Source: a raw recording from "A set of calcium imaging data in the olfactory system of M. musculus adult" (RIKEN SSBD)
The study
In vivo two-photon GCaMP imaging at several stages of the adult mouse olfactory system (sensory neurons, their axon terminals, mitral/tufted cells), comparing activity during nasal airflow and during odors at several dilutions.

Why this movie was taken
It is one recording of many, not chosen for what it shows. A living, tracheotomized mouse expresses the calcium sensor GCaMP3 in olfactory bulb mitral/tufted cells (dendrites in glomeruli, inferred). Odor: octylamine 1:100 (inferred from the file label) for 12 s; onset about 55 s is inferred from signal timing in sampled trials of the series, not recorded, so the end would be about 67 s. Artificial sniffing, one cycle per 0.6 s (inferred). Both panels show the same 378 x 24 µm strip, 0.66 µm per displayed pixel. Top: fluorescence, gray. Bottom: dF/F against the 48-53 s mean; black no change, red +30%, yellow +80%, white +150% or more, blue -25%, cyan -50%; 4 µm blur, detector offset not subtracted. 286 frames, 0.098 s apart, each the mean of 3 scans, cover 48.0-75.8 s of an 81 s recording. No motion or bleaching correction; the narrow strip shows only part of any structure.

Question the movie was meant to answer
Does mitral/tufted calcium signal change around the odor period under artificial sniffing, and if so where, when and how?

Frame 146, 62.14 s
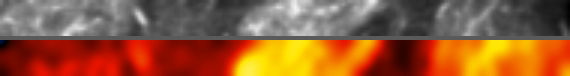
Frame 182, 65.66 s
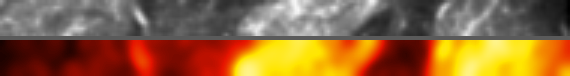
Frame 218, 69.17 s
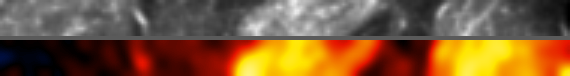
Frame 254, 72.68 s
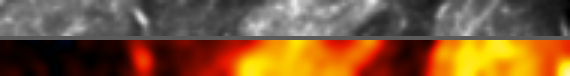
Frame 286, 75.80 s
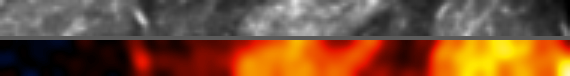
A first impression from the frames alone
Tuft calcium stays high in the dim glomerulus after its sniff pulse has gone. Frames: the dim patch stays near +66-75% from about 69 s to 75.8 s and looks nearly the same in successive frames. The central glomerulus still alternates between higher (67.80, 70.24 s) and lower (67.02, 69.36 s) moments. My earlier measurements put the dim patch pulse at about 25% trough to peak before 66.7 s and almost zero by 72 s. Established: GCaMP3 decay is much faster than this plateau, and after-responses of mitral cells to odor have been described. Inference: the tufts switch from breath-by-breath drive to tonic drive. This could come from odor held in mucus, sensory after-firing or recurrent excitation among sister cells. That level and rhythm separate in one glomerulus but not in the other is not explained by the background.

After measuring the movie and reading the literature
Smell response outlasts its own sniff rhythm
In four of four repeats in one field of a mouse's olfactory bulb, a patch of output-cell dendrites stayed strongly active for about 8 seconds after a 12-second odor had probably ended, but almost stopped pulsing with each sniff, while its neighbor kept a weaker pulse.

Mitral and tufted cell dendrites in a glomerulus normally pulse with each sniff. Their cause cannot be tested in these files: there is no valve or breathing record, sensory-axon recording of this field, airflow-off trial or calcium-insensitive channel. What follows is one patch in one field, seen in four repeats.

The observation holds in 4 of 4 trials. During odor the dim patch averages 125% above baseline and swings 48% each sniff in the main movie; from 69.6 to 75.0 s it still averages 115%, with a swing of 2.0% (noise 4.5%). Across trials 87-98% of the level and 2-12% of the pulse remain; the central glomerulus keeps 70-77% and 26-37%. The late pulse is within noise in two trials and small but real in two. It is clearly below its pre-odor size in 3 of 4. The central glomerulus still pulses in 4 of 4, so airflow continued.

The first reader's contrast is too sharp. The central glomerulus also loses more pulse than level, and its level decays about as slowly. What sets the dim patch apart is degree and timing: its pulse halves 12.1-13.2 s after onset, 2.4-3.5 s before the neighbor's.

Clipping and repeated frames are absent. Fine structure correlates 0.99 between odor and after-odor, gray and colour readouts agree, and no pulse hides at a nearby rate. Averaging three scans removes only about 4% of a sniff-rate pulse. Indicator saturation is unlikely, since the same level carried a 48% pulse. The excerpt ends before recovery.

The timing fits the end of a 12 s odor, which is inferred. My leading guess, at about 0.4, is that fresh odor pulses stop while octylamine retained in the nose drives sensitive sensory neurons almost steadily. Against it, the left glomerulus is back near baseline in two trials, so retention would have to be receptor-specific, and one odor end does not by itself explain the neighbor's later decline. Self-sustained tuft excitation has precedent. Cancellation by washout or lateral inhibition fits a pulse turned by 136-163 degrees in the two trials where it is measurable, against 20-37 degrees for the neighbor. A switch of drive is therefore only partly supported: the signal shows it, the drive is unmeasured.

The nearest paper opened, PMC8059884, reports tonic, respiration-uncoupled glutamate in some glomeruli, slow return after odor, and suggests sorption or clearance. What is left as new is one glomerulus changing from pulsed to nearly tonic around odor end at nearly unchanged level. The probable source paper was not readable and may plot this trace.

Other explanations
1. Self-sustained tuft activity (external tufted or sister-cell excitation), about 0.2. For: mitral excitation outlasting any sensory-terminal response is published. Against: a level so near the odor mean for 8 s. Not testable here.
2. Counter-phase cancellation, from lateral inhibition by pulsing C or from clean-air washout opposing airflow drive, about 0.15; could coexist with the best explanation. For: D's late pulse is below pre-odor size in 3 of 4 and turned by 136-163 degrees in the 2 of 4 where it is measurable. Against: not measurable in the other 2; sub-threshold in size.
3. Sensory-neuron after-firing or transduction saturation without retained odor, about 0.15. Not testable here.
4. Others, about 0.1 together. Indicator saturation: unlikely, because the same mean level carried a 48% pulse. Desynchronised tufts: three D subregions all lose the pulse; finer mixing is not excluded. Focus or gain change: odor-versus-after structure in D correlates 0.99 in 4 of 4, though a calcium-insensitive channel is lacking. Stopped airflow: rejected by C in 4 of 4.

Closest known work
NEAREST OPENED: PMC8059884 (passages by keyword), glutamate imaging on mitral/tufted dendrites. Same: tonic signal without respiratory coupling in some glomerulus-odor pairs, differences between glomeruli for one odor, sniff coherence falling with concentration, some increases returning slowly after odor offset, and sorption or clearance suggested. Differs: glutamate, not calcium; tonic form described with odor present. LEFT AS NEW: the same glomerulus going from strongly pulsed to nearly tonic around odor end at 87-98% of its level, 4 of 4 trials of one field.
PMC6597857 (opened, passages): mitral excitation outlasting sensory input, often beyond the 4 s between inhalations. Differs: not a loss of rhythm.
PMC7378796 (opened, passages): sniff-locking of sensory and projection neurons; no post-odor decoupling in the passages seen.
PMC4219419 (opened, passages): 15 s odors, slow rise and decay and off responses in mitral cells; not sniff-resolved in the passages seen.
PMC3610170, PMC5719977, PMC4672005, PMC4585128 (opened, passages): no match in the passages seen.
PMC3761593, Patterson et al. 2013, odor 'afterimage' (title cited; not readable): persistence after odor by title; rhythm not checked.

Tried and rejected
Clipping in D (none); repeated frames (none); drift (at most 0.2 native pixel) and structure change (0.99); colour-map distortion (gray and colour agree); a late D pulse hidden at a shifted sniff rate (scan 1.40-1.94 Hz gives at most 6.0%); airflow stopped (C pulses).
Averaging and excerpting: averaging 3 scans would cut a 1.67 Hz pulse by only about 4%, equally before and after. A constant detector offset cannot change the kept fractions, since it scales level and pulse alike (inference). The excerpt ends at 75.8 of 81 s, so when D finally recovers is not seen. A thin 24 µm strip and one focal plane leave other parts of the glomerulus unseen. None of these could create the loss of pulse.
My own claims withdrawn: that collapse tracks onset in FOV1_1, and that D falls below its pre-odor pulse in all four (3 of 4 resolved).
No published pulsed-to-tonic switch at odor end was found in 10 searches, which cover open-access titles and abstracts only. FOV1_3 was not available.

